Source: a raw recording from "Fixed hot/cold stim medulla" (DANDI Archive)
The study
The authors image neurons of live larval zebrafish by two-photon microscopy while the water flowing past the fish is warmed and cooled, to ask how neurons of the medulla represent hot and cold.

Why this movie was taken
It is one of many recordings; hindbrain planes were imaged one after another, each during its own run of the temperature sequence. This is fish 89, 7 days post fertilisation, nac -/-; Elavl3-H2B:GCaMP6s, plane index 7, aimed at the medulla; neighbouring regions may be included. The calcium indicator is in neuronal nuclei: each small spot is a nucleus, brighter when its neuron is active. One grey panel, 0.893 µm pixels, 0-1068 s, 171 frames, each a 6.3 s average, so faster changes are blurred. Approximate temperatures: 24.8 °C at start; 18.2 by 76 s; 25.8 by 102 s; 24.1 by 133 s; 31.8 by 160 s; 28.8 by 192 s; 34.9 by 220 s; 32.6 at 247-318 s; 18 at 408-495 s; 25.4 at 537-623 s; about 33 at 652-738 s; 25.4 by 803 s; 24.2 by 865 s; 18 at 918-968 s; 30 at 1003-1016 s; 25.2 by 1049 s; 31.9 at end. Light smoothing, fixed contrast, gamma 0.75; no motion or bleaching correction. Focus may drift; the view may be rotated or mirrored.

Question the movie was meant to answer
Does nuclear calcium in neurons of this plane change with water temperature, and if so where and when?

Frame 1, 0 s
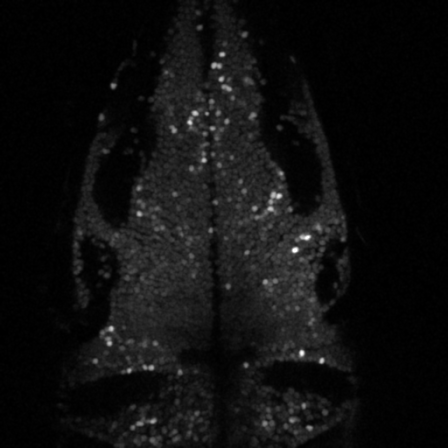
The hindbrain of this living larva is being sampled at near-baseline temperature, before the first cooling. Thousands of neuronal nuclei, carrying H2B:GCaMP6s, pack both halves of the brain on either side of a dark midline. The narrowing end is probably the caudal medulla, leading toward the spinal cord, and the broad end probably reaches the cerebellum or midbrain. Dark lateral areas lack labelled nuclei and are probably neuropil, where axons and dendrites meet, or spaces in the tissue.

Larval zebrafish adjust swim rate and turning to temperature, and brainstem circuits take part in this control (PMC12151342). Somatosensory neurons, including those of the trigeminal ganglia, probably supply the thermal signals, though the route for cold is less certain. Firing raises calcium, which reaches the nucleus and brightens the indicator; nuclear GCaMP6s decays over seconds, so it reports sustained or recent activity rather than single spikes. The changing water temperature will test which neurons follow warmth, cold, or the change itself.

At about 24.8 °C most nuclei are dim, so widespread strong activation is not evident. Scattered neurons are bright: near the caudal midline, in a lateral medullary group stronger on one side, and at the broad end. They may be spontaneously active, but one frame cannot separate activity from high indicator expression, so their temperature tuning is still unknown.

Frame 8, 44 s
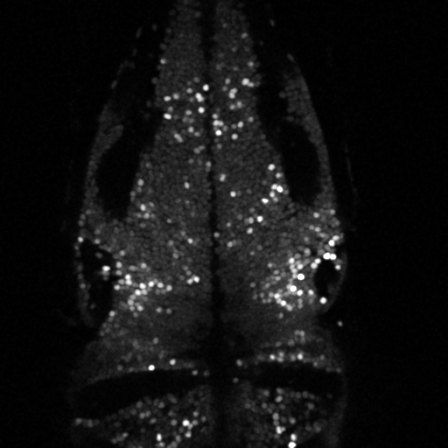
Two mirror-image groups of neurons in the rostrolateral hindbrain become active, probably because the water is cooling toward 18 °C. Only a few of their nuclei are bright at 13 s. Both groups emerge by 25 s and recruit more members through 44 s, including neurons lining the lateral dark space on the stronger side. Such a steady build-up suggests sustained drive, perhaps trigeminal cold input relayed through local circuits, with slow nuclear calcium smoothing the rise. Bilateral symmetry argues against chance firing, but arousal or swimming commands could also recruit both sides. One cooling cannot separate preference for cold from response to falling temperature.

The caudal medullary neurons differ: many are already bright by 6-13 s and change little afterward, suggesting tonic activity or high expression. The focal plane shifted during those first seconds, so their apparent gain over 0 s is not evidence of a temperature response. Most other neurons remain dim, so the response is regional.

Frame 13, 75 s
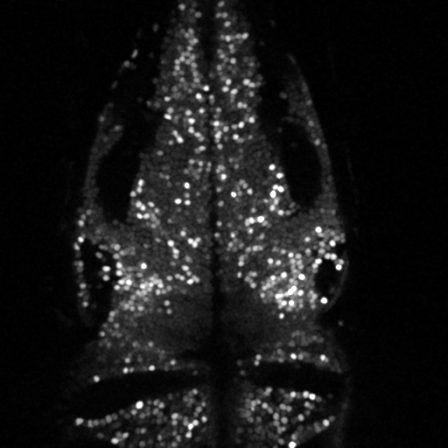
As the water approaches its cold extreme of about 18 °C, activity spreads from the rostrolateral groups to neurons through much of the medulla on both sides. Recruitment is gradual to 63 s, as scattered medial and lateral medullary nuclei brighten. It then accelerates: at 69 s more of them join, and by 75 s many previously dim nuclei in the caudal medulla, toward the spinal cord, are bright. Neurons at the broad end also become more active.

This order fits cold drive reaching rostral hindbrain circuits first and then recruiting premotor or reticulospinal networks, but that pathway is a guess. The late caudal surge could equally reflect a swim attempt or arousal, or a higher cold threshold.

Some early responders beside the lateral dark space on the stronger side peak near 57-63 s and dim by 75 s while cooling continues, hinting at adaptation or sensitivity to cooling rate, although slight focus drift could contribute. The medial zone just rostral to the lateral groups stays quiet, so recruitment remains selective.

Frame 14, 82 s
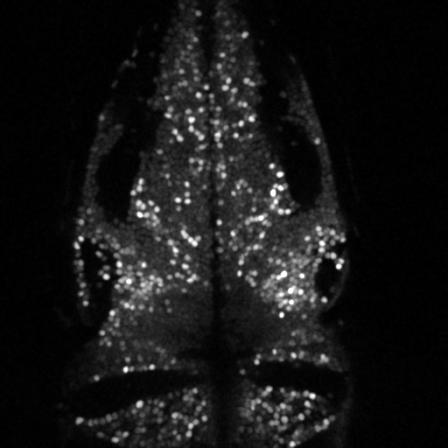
The hindbrain's broad activation recedes as the water passes its cold extreme and begins to rewarm. The neurons nearest the spinal cord change most: two thirds of those that lit up at 75 s have already dropped out. The rostrolateral groups weaken much less, by about a fifth of their gain on each side, and most of their members are still bright. Their drive has probably begun to fall, with slow nuclear calcium clearance sustaining the glow.

The brief caudal surge looks more like a burst, perhaps tied to a swim attempt or arousal, than a steady cold code, but rewarming could also end it.

Medullary neurons beside the large lateral dark spaces mostly stay bright, and a few medial neurons gain signal, so the network is changing membership rather than simply shutting off. These few gains could reflect sensitivity to warming or delayed recruitment. Slight focus drift could contribute to single-nucleus changes, so tuning needs the later cold periods.

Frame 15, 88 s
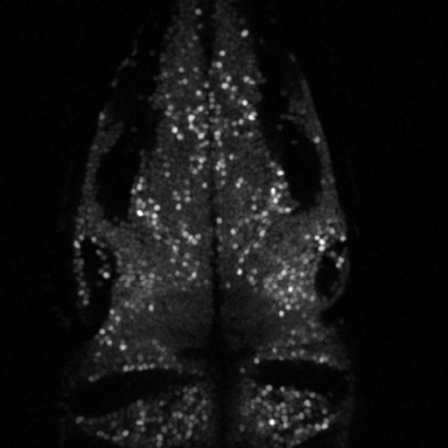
The cold-associated activity is now collapsing on both sides of the hindbrain as the water rewarms. Both rostrolateral groups dim sharply: the weaker one sinks to a faint haze, while the stronger keeps only a few bright nuclei. A fall this large within one 6 s step is about what calcium clearance and slow GCaMP6s decay would produce once firing has dropped, so the drive had probably already weakened by 82 s. Active inhibition by warming is not needed to explain it.

The medullary neurons beside the large lateral spaces, which had held on, now begin to fade too, as do the oblique medial strings, so their persistence probably reflected slower decay or longer firing. Many nuclei near the caudal midline stay bright, consistent with tonic activity or high expression. A few medial neurons hold or gain signal, but no coherent warming-activated group has appeared. Slight focus drift may exaggerate the dimming on the weaker side.

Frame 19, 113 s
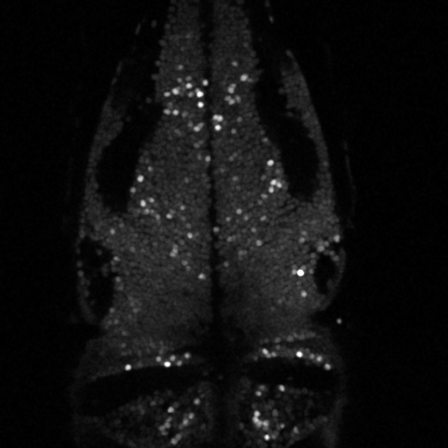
The rostrolateral groups have fallen nearly silent on both sides as the water returns to about 25 °C, so drive that built up during cooling does not outlast it by much. Most of the glow is gone by 101-107 s, but this decline cannot all be read as calcium loss. The hindbrain smears at 94 s, perhaps because the larva moved, and the section then settles at a different depth: the lateral spaces change outline, and tightly packed dim nuclei now appear in the rostral medial zone. That zone's earlier quiet may therefore partly reflect few nuclei in the plane, rather than selective recruitment.

Small clusters beside the lateral spaces and neurons near the caudal midline stay bright, compatible with tonic activity or high expression. One very bright neuron persists near the former stronger group from 101 s. By 113 s, neurons along the rostral rim brighten on both sides, but they may have just entered focus, so this is not yet a warming response.

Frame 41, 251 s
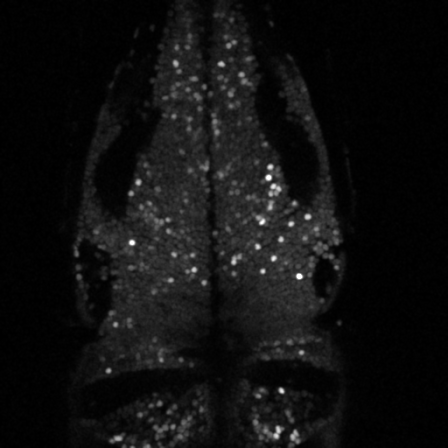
Strong heating recruits hindbrain neurons in stages. Through the first warm step, near 32 °C at 157-160 s, most of the medulla changes little, but neurons around the rostrolateral dark space on the stronger side begin to brighten and remain raised through 207 s. Some of these nuclei enter the plane as the tissue shifts with warming, but they are also brighter at 163 s than in the similar section at 107 s, near 25 °C. Near the 35 °C peak, at 220-226 s, their counterparts on the other side join, along with oblique strings of neurons beside the large lateral spaces. This bilateral activity fits heat drive, perhaps trigeminal, although cold also engaged the rostrolateral region.

By 251 s, at about 32.6 °C, the neurons around the rostrolateral spaces have dimmed, while scattered medullary neurons, more on the stronger side, and many caudal neurons near the spinal cord are bright. This resembles a handover to motor-related circuits, but arousal or slight focus drift could contribute.

Caudal midline neurons fade from 157 s, so high expression alone now seems less likely. Rostral rim neurons on the stronger side flare at 151-176 s, then dim by 195-201 s despite renewed warming, so any warm response there is brief.

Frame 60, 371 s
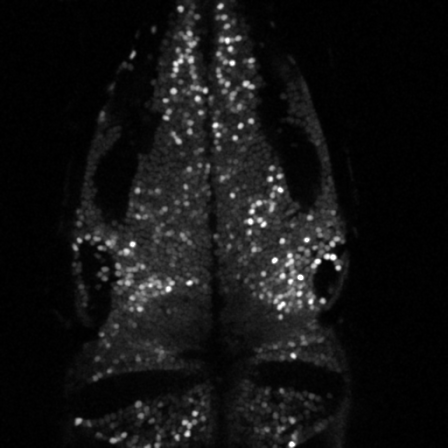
A brief burst interrupts the warm hold, and then falling temperature recruits the cold-associated network. At 251-289 s firing patterns barely change, so the activity called a handover to motor circuits is a sustained state; it could be warm-tuned or tonic. At 302 s, still near 32.6 °C, the oblique medullary strings brighten together on both sides, by about half, while the hindbrain smears. A swim or struggle with motor drive probably explains this, since temperature is steady. The strings fade over 308-320 s; the section also sits briefly at another depth, which may exaggerate the change, and the earlier pattern mostly returns by 333 s.

Recruitment by cooling is staged. Neurons nearest the spinal cord and a cluster medial to the caudal part of the lateral space on the stronger side emerge by 333 s, near 30 °C, and strengthen by 352 s, when the rostrolateral groups are only beginning to brighten. By 371 s both rostrolateral groups are strongly active.

Interpolation puts the water near 24 °C, about the level at which the rostrolateral neurons were quiet at the start. Their drive therefore probably depends on falling temperature, or on cold relative to recent warmth, rather than a fixed cold threshold, though arousal remains possible.

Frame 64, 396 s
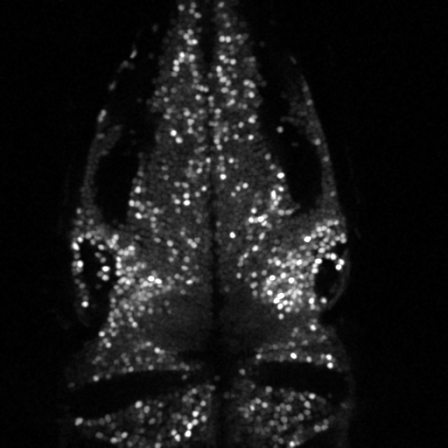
The cooling response deepens and spreads as the water nears about 20 °C by interpolation. Both rostrolateral groups fill in steadily from 371 to 390 s as dim neurons between the first responders brighten. On the less active side, recruitment also extends rostrally along the lateral margin. Medial and lateral medullary neurons join more gradually from 383 s, and by 396 s dimmer caudal nuclei near the midline fill in too.

As in the first cooling, the medial medulla lights up after the rostrolateral groups, which makes a link to cooling more convincing than chance arousal. The neurons nearest the spinal cord break that order: in the first cooling they surged only at the cold extreme, but here they brightened earlier, during the fall from warmth, and by 377-396 s they have reached a plateau while the rostrolateral groups still climb. They are probably driven by falling temperature in the warm range, not by cold itself. Growing cold input probably brings successively less sensitive neurons to threshold elsewhere, although recurrent excitation or swim commands could also spread the activity.

Within the early cluster beside the lateral space on the stronger side, several neurons dim by 383-390 s while close neighbours stay bright or strengthen. This mixture suggests that some adapt or respond only early in cooling, while others sustain firing; slight focus drift could contribute. The coming hold at 18 °C can separate responses to falling temperature from responses to cold itself.

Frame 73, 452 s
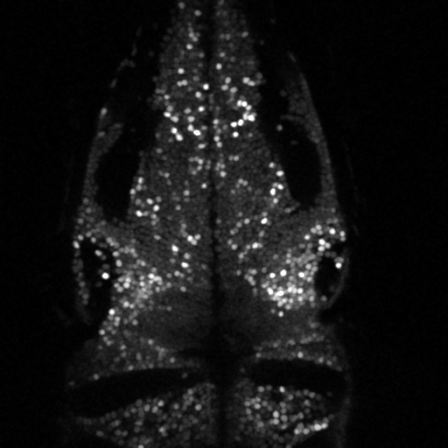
The hindbrain's cold response separates into fading and sustained components once the water holds at about 18 °C. Both rostrolateral groups and the oblique medullary strings keep strengthening to about 415 s, then fade gradually, although the cold persists. Falling drive, through adaptation of sensory input, synaptic depression or growing inhibition, probably explains this better than rewarming.

A dense core of the stronger rostrolateral group is still bright at 452 s, some 40 s into the hold. Its counterpart and the neurons bordering the lateral spaces have dimmed more. Calcium cleared much faster during the first rewarming, so the core is probably still being driven by cold itself. This corrects the earlier emphasis on falling temperature: both rate and level seem to matter.

The medulla nearest the spinal cord dims from 427 s, while neurons just rostral to it brighten on both sides through 452 s. They may be late cold-sensitive or motor-related neurons; slight focus drift could contribute.

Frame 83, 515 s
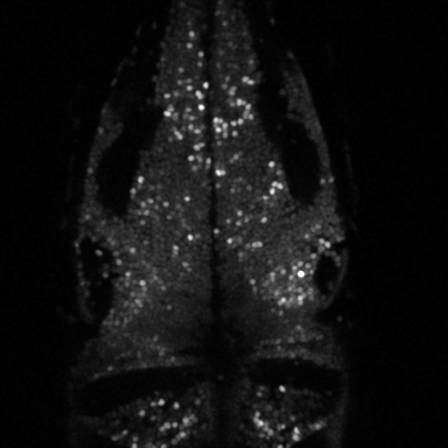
The rostrolateral neurons keep firing through most of the 18 °C hold, then lose their drive soon after rewarming begins. The stronger group looks brighter at 465-471 s and eases by 484-503 s, while its counterpart also stays active. A slight focus shift may exaggerate the rebound, but the earlier fading was clearly not a steady decline, and sustained cold drive is bilateral.

By 515 s both groups have dimmed sharply, and only a few strong neurons remain in the stronger core. Interpolation puts the water near 21-22 °C, colder than when both groups were strongly active on the way down at 371 s. This hysteresis suggests that rising temperature withdraws cold drive, through sensory adaptation or perhaps inhibition, so absolute temperature alone cannot explain their activity.

Many medullary neurons weaken too, but less completely. A few near the midline, brightening from 465-484 s, remain bright and may be slower, motor-related or tonic. Different neurons brighten at the broad end by 515 s, possibly with warming, though focus drift could contribute.

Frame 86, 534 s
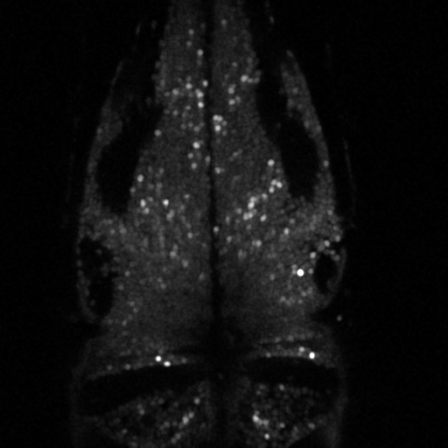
Rewarming now shuts down most cold-driven hindbrain activity while recruiting a small, separate set of neurons. As the water climbs from about 21-22 °C toward 25 °C, both rostrolateral groups fade progressively, leaving one very bright neuron on the stronger side. That cell has persisted since 101 s, so it is probably tonic or highly expressing. The caudal medullary neurons lose members too: an arc on the stronger side dims sharply by 521 s, while a paramedian cluster fades more slowly.

Against this decline, an oblique string medial to the large lateral space on the stronger side brightens at 521-528 s. Its steady neighbours make focus drift a weaker explanation. A few opposite neurons also gain signal, suggesting sensitivity to rising temperature or release from cold-driven inhibition.

Neurons along the rostral rim, probably cerebellar, light up on one side at 528 s and the other by 534 s, recalling 113 s. This makes a rewarming link more plausible, though smearing at 534 s suggests movement. Neurons at the broad end dim despite continued warming, weakening their earlier reading as warming-driven.

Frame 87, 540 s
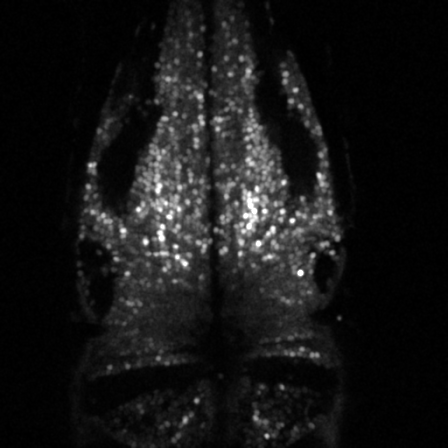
The medulla fires almost as a whole, with hundreds of neurons on both sides brightening within one 6 s step. Activity is densest in the oblique strings and beside the large lateral spaces, where signal more than doubles, and it extends to the outer margins of those spaces and toward the spinal cord. The tissue outlines hold, and the very bright rostrolateral neuron and the broad end barely change, so neither a focus jump nor a global gain in signal explains this.

Cold recruitment took tens of seconds and was strongest rostrolaterally. This surge is abrupt, arises as the water levels off near 25 °C, engages the rostrolateral cores only modestly and spares the rostral medial zone. It therefore probably reflects a strong swim or struggle, with motor commands and sensory feedback combining; the smearing at 534-540 s supports movement, and many larval hindbrain neurons are known to fire with swim bouts (PMC6134141). A delayed rewarming response remains possible. The strings also brightened together at 302 s with steady water temperature, so thermal change is not required for such events.

The brightest rostral rim neurons have already dimmed while their neighbours glow modestly, so their 528-534 s flare may have been movement-related rather than thermal.

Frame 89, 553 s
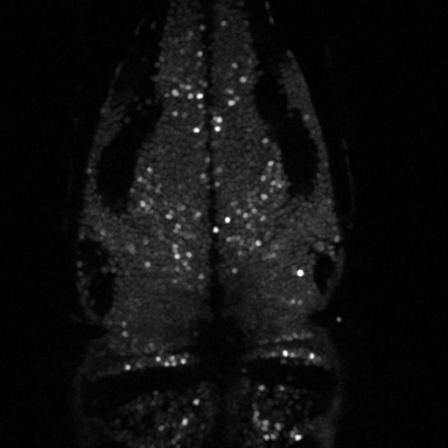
The medulla's near-global burst ends as abruptly as it began: most recruited neurons on both sides are clearly dimmer by 547 s and close to baseline by 553 s. The water is holding near 25.4 °C, so no temperature change explains the collapse. A brief drive, probably a swim or struggle, followed by calcium clearance and slow GCaMP6s decay fits better than a sustained thermal response. The oblique strings keep a scattered glow longest, perhaps because they were driven hardest.

A small set of neurons does the opposite. Paramedian neurons toward the spinal cord and two at the midline farther rostrally brighten at 547 s and stay bright at 553 s while their neighbours fade. They may be released from inhibition during the burst or carry a post-movement state, though a slight focus shift could contribute.

Rostral rim neurons brighten again on both sides, so their dimming at 540 s did not end their activity. The movement-only reading is weaker, and a slow response to rewarming remains possible.

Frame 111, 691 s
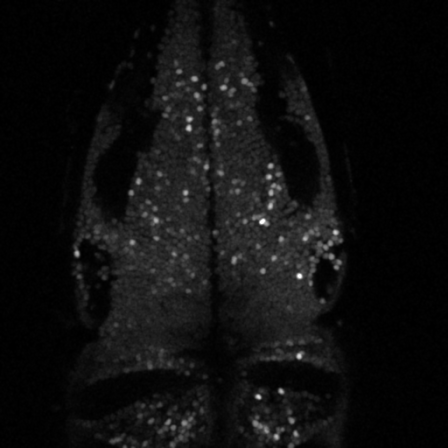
Heating again engages neurons around the rostrolateral dark spaces while caudal medullary activity is reorganised. Through the 25.4 °C hold to 622 s, a bright row near the caudal midline stays active, making persistent firing near baseline more likely than the brief post-burst state suggested at 553 s; the two rostral midline neurons fade.

As the water warms toward 33 °C, that row dims by 647 s. Neurons around the rostrolateral space on the stronger side brighten to a peak near 660-666 s and remain raised at 691 s, with fewer and weaker counterparts opposite. Rostral rim neurons fade overall, though on the stronger side they first flare at 653-660 s. All three changes echo the first heating, strengthening a thermal link: heat probably drives the lateral neurons while directly or indirectly suppressing the caudal row.

A paired set beside the caudal midline peaks near 666 s, then weakens during the hold, suggesting an adapting response. Neurons at the broad end also gain activity. However, the section moves with warming between 622 and 653 s and comes to lie where it lay in the first heating, so some nuclei are newly in view rather than newly active.

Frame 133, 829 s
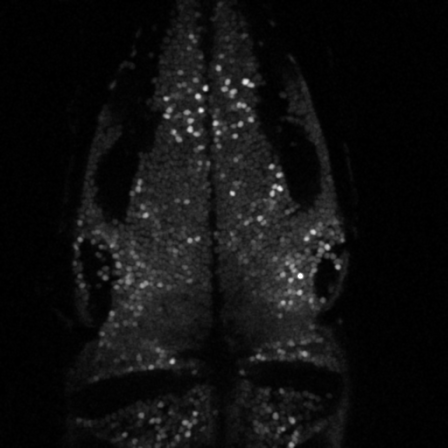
Cooling from about 33 °C recruits the cold-associated hindbrain network again, although the water only returns to about 25 °C. During the warm hold, at 716-735 s, the pattern changes modestly. By 760 s, at roughly 30 °C by interpolation, the cluster medial to the large lateral space on the stronger side expands, recalling its early response at 333-352 s. Caudal medullary neurons brighten strongly on both sides from 767 to 785 s, and by 804 s both rostrolateral groups are clearly active. Both groups were quiet near this temperature at the start, so cooling relative to recent warmth probably drives them.

This repeats the order of the previous cooling from warmth: neurons nearest the spinal cord and the medial cluster lead by about 30 s, then the rostrolateral groups follow. The leaders therefore probably prefer a fall from warmth, whereas the rostrolateral groups need a lower temperature; motor or arousal signals could still contribute.

As the temperature nearly levels off, neurons nearest the spinal cord dim by 829 s, while those just rostral stay bright and both rostrolateral groups persist. The former probably follow cooling rate more closely; the latter adapt more slowly. Activity at the broad end also falls with this cooling, fitting warm sensitivity, though slight focus drift could contribute.

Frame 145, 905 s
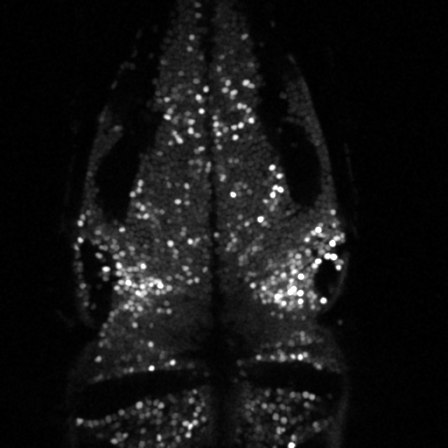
The rostrolateral neurons first partly lose, then regain, their cold drive. From 829 to 854 s, with the water drifting only slightly below 25 °C, both groups fade to a faint haze with a few bright cells, so the drive left by the previous cooling adapts once temperature nearly stops falling. As steeper cooling begins, scattered members brighten on both sides by 867 s. The groups then fill in rapidly, forming dense cores by 905 s, near 20 °C by interpolation, and extending along the lateral spaces. Like the first cooling, this one starts near baseline rather than from strong heat, so immediate warmth is not required; faster cooling and lower temperature probably both contribute.

Caudal neurons beside the midline were already bright and gain about a quarter by 898-905 s, a slow rise with cold that fits a signal of temperature level as well as a persistent state. Those nearest the spinal cord, active when the water fell from 33 °C, hardly respond, which fits their preference for a fall from warmth. Scattered medial neurons join from 880 s. The rostral medial zone stays quiet, so recruitment remains selective.

Broad-end and some rostral rim neurons also brighten by 892-905 s, so my warm-sensitive reading of the broad end does not hold for that whole population; arousal or mixed tuning is possible.

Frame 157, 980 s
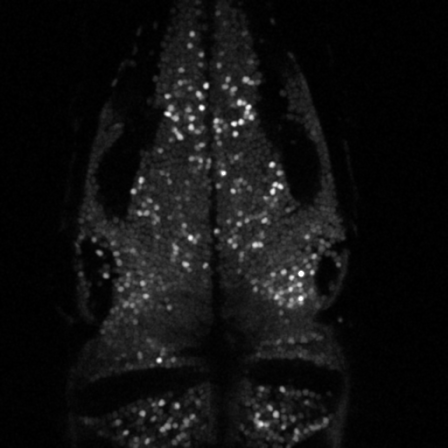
The cold response peaks, adapts during the 18 °C hold, then collapses on rewarming, as in the long cold hold. Both rostrolateral groups are densest at 917-930 s, while neurons in the oblique medullary strings on both sides join mainly from 917 to 930 s, lagging behind them. This lag fits lower cold sensitivity or relay through slower circuits.

From 942 to 955 s both groups fade although the cold persists, yet many members keep firing through 967 s, so sustained cold drive remains beneath the adapting component. Very bright neurons lining the stronger side's lateral space weaken earliest, by 930-942 s, suggesting that they favour falling temperature.

By 980 s, only near 20 °C by interpolation, the weaker group has nearly emptied and the stronger keeps a reduced core. In a closely matching section at 892 s, with the water falling through about 21 °C, both groups were much brighter. This repeats the hysteresis with focus nearly controlled, supporting withdrawal of cold drive by warming. Caudal neurons beside the midline hold through the cold and dim only partly by 980 s, so they adapt little and probably track cold level or a slow state. Rostral rim neurons were bright at 924-930 s and have faded by 974-980 s, as cooling-driven activity would.

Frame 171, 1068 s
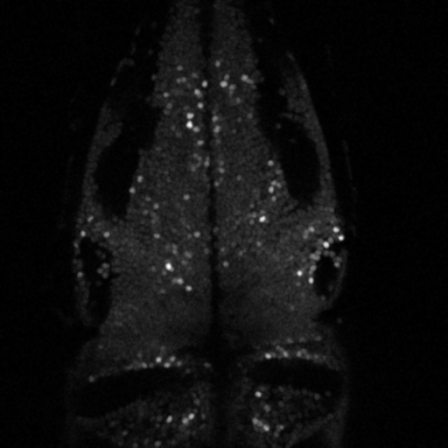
The hindbrain shows another near-global burst during rewarming, then a heat-associated response. At 986 s, near 23 °C by interpolation, neurons brighten and smear across both sides of the medulla, most densely in the oblique strings, as at 540 s, and they stay bright at 993 s, near 25-26 °C. The burst fades by 999 s and is gone by 1005 s, along with the remaining rostrolateral cold activity. Movement drive is probable, and its return during rewarming makes a warming-triggered swim more plausible; however, the strings also fired together at 302 s in steady warmth.

Rostral rim neurons are bright on both sides by 1005-1011 s, which fits a delayed rewarming response or a post-burst state.

Cooling from 30 to 25 °C barely engages the rostrolateral groups, so cooling relative to recent warmth is insufficient. The brief, milder warmth may not have reset circuits still adapted to cold.

By 1068 s, near 32 °C, neurons around the stronger side's rostrolateral space brighten, with fewer opposite. Some of these nuclei come into view as the section shifts with warming. Others, visible in a similar section at 1005-1011 s near 30 °C, were dimmer then, so heat probably still contributes.

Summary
Thermal signals engage selected neurons in this larval hindbrain, and nuclear GCaMP6s reports their recent firing; the sensory route, perhaps trigeminal, is not imaged. Cooling builds activity over tens of seconds in two rostrolateral groups, one per side, and usually spreads to medullary neurons (25-75, 352-415 and 867-930 s). During the 18 °C holds the groups partly adapt but keep firing (452-503, 942-967 s), then lose their drive early in rewarming (515, 980 s). Cooling from 33 °C to only 25 °C also recruits them (804 s), so recent temperature matters as well as its level. Caudal neurons split in two: those beside the midline rise in cold, adapt little and dim with warmth, while those nearest the spinal cord fire mainly as the water falls from warmth (333-377, 767-804 s), ahead of the rostrolateral groups. Heating engages a smaller set around the rostrolateral dark spaces, stronger on one side (157-226, 660-691, 1068 s). At 540 and 986-993 s most of the medulla fires in an abrupt burst, and at 302 s the oblique strings do so more narrowly; all three come with smearing and are probably linked to movement.

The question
Partly answered. Nuclear calcium clearly changes with temperature. The strongest evidence is the rostrolateral cold response: quiet at 0 and 113 s, it builds bilaterally in all three coolings to 18 °C, is dense at 452 s, and is nearly gone at 691 and 1068 s; separate runs at two nearby planes of this fish show it too. Caudal neurons beside the midline follow temperature most closely, inversely. Heat responses are sparser but recur around the rostrolateral spaces. Rostrolateral cold neurons appear to combine temperature level, direction of change and history. The movie cannot assign tuning to many single neurons: the tissue moves along the body axis with each warming and cooling, roughly following the rate of temperature change, so different nuclei enter the plane at different temperatures. This matters most for the heat responses. It also cannot show whether responses are sensory or motor, since movement is unrecorded.

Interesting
1. Cold-driven neurons show hysteresis: the rostrolateral groups are active near 24 °C during cooling (371 s) but mostly silent at 21-22 °C during rewarming (515 s), and nearly the same section is much brighter while cooling through 21 °C (892 s) than while rewarming through 20 °C (980 s). Slow calcium clearance would act the opposite way. Sensory adaptation or warming-driven inhibition could cause this. I am confident of the effect, not its cause. Imaging trigeminal neurons during matched ramps, then blocking inhibition, would separate these.

2. Medullary bursts at 540 and 986-993 s fall during or just after rewarming from 18 °C. Runs at two nearby planes also burst during the last rewarming, but they show bursts during heating or cooling as well, and this movie has a restricted one in steady warmth (302 s). Warming may therefore raise the chance of a swim or struggle without being required. Repeated rewarmings with tail or motor-nerve recording would test it.

3. Rostral rim neurons, probably cerebellar, brighten twice around each cold period: during cooling to 18 °C (63, 408-415, 924 s), then again after rewarming (113, 547-553, 1005-1011 s), with a dip between. They dim in sustained heat after a brief flare on one side (151-176, 653-660 s). They may respond to temperature change, arousal or movement. My confidence is low because focus shifts. Volumetric imaging with cell-type markers and paralysed fish would help.

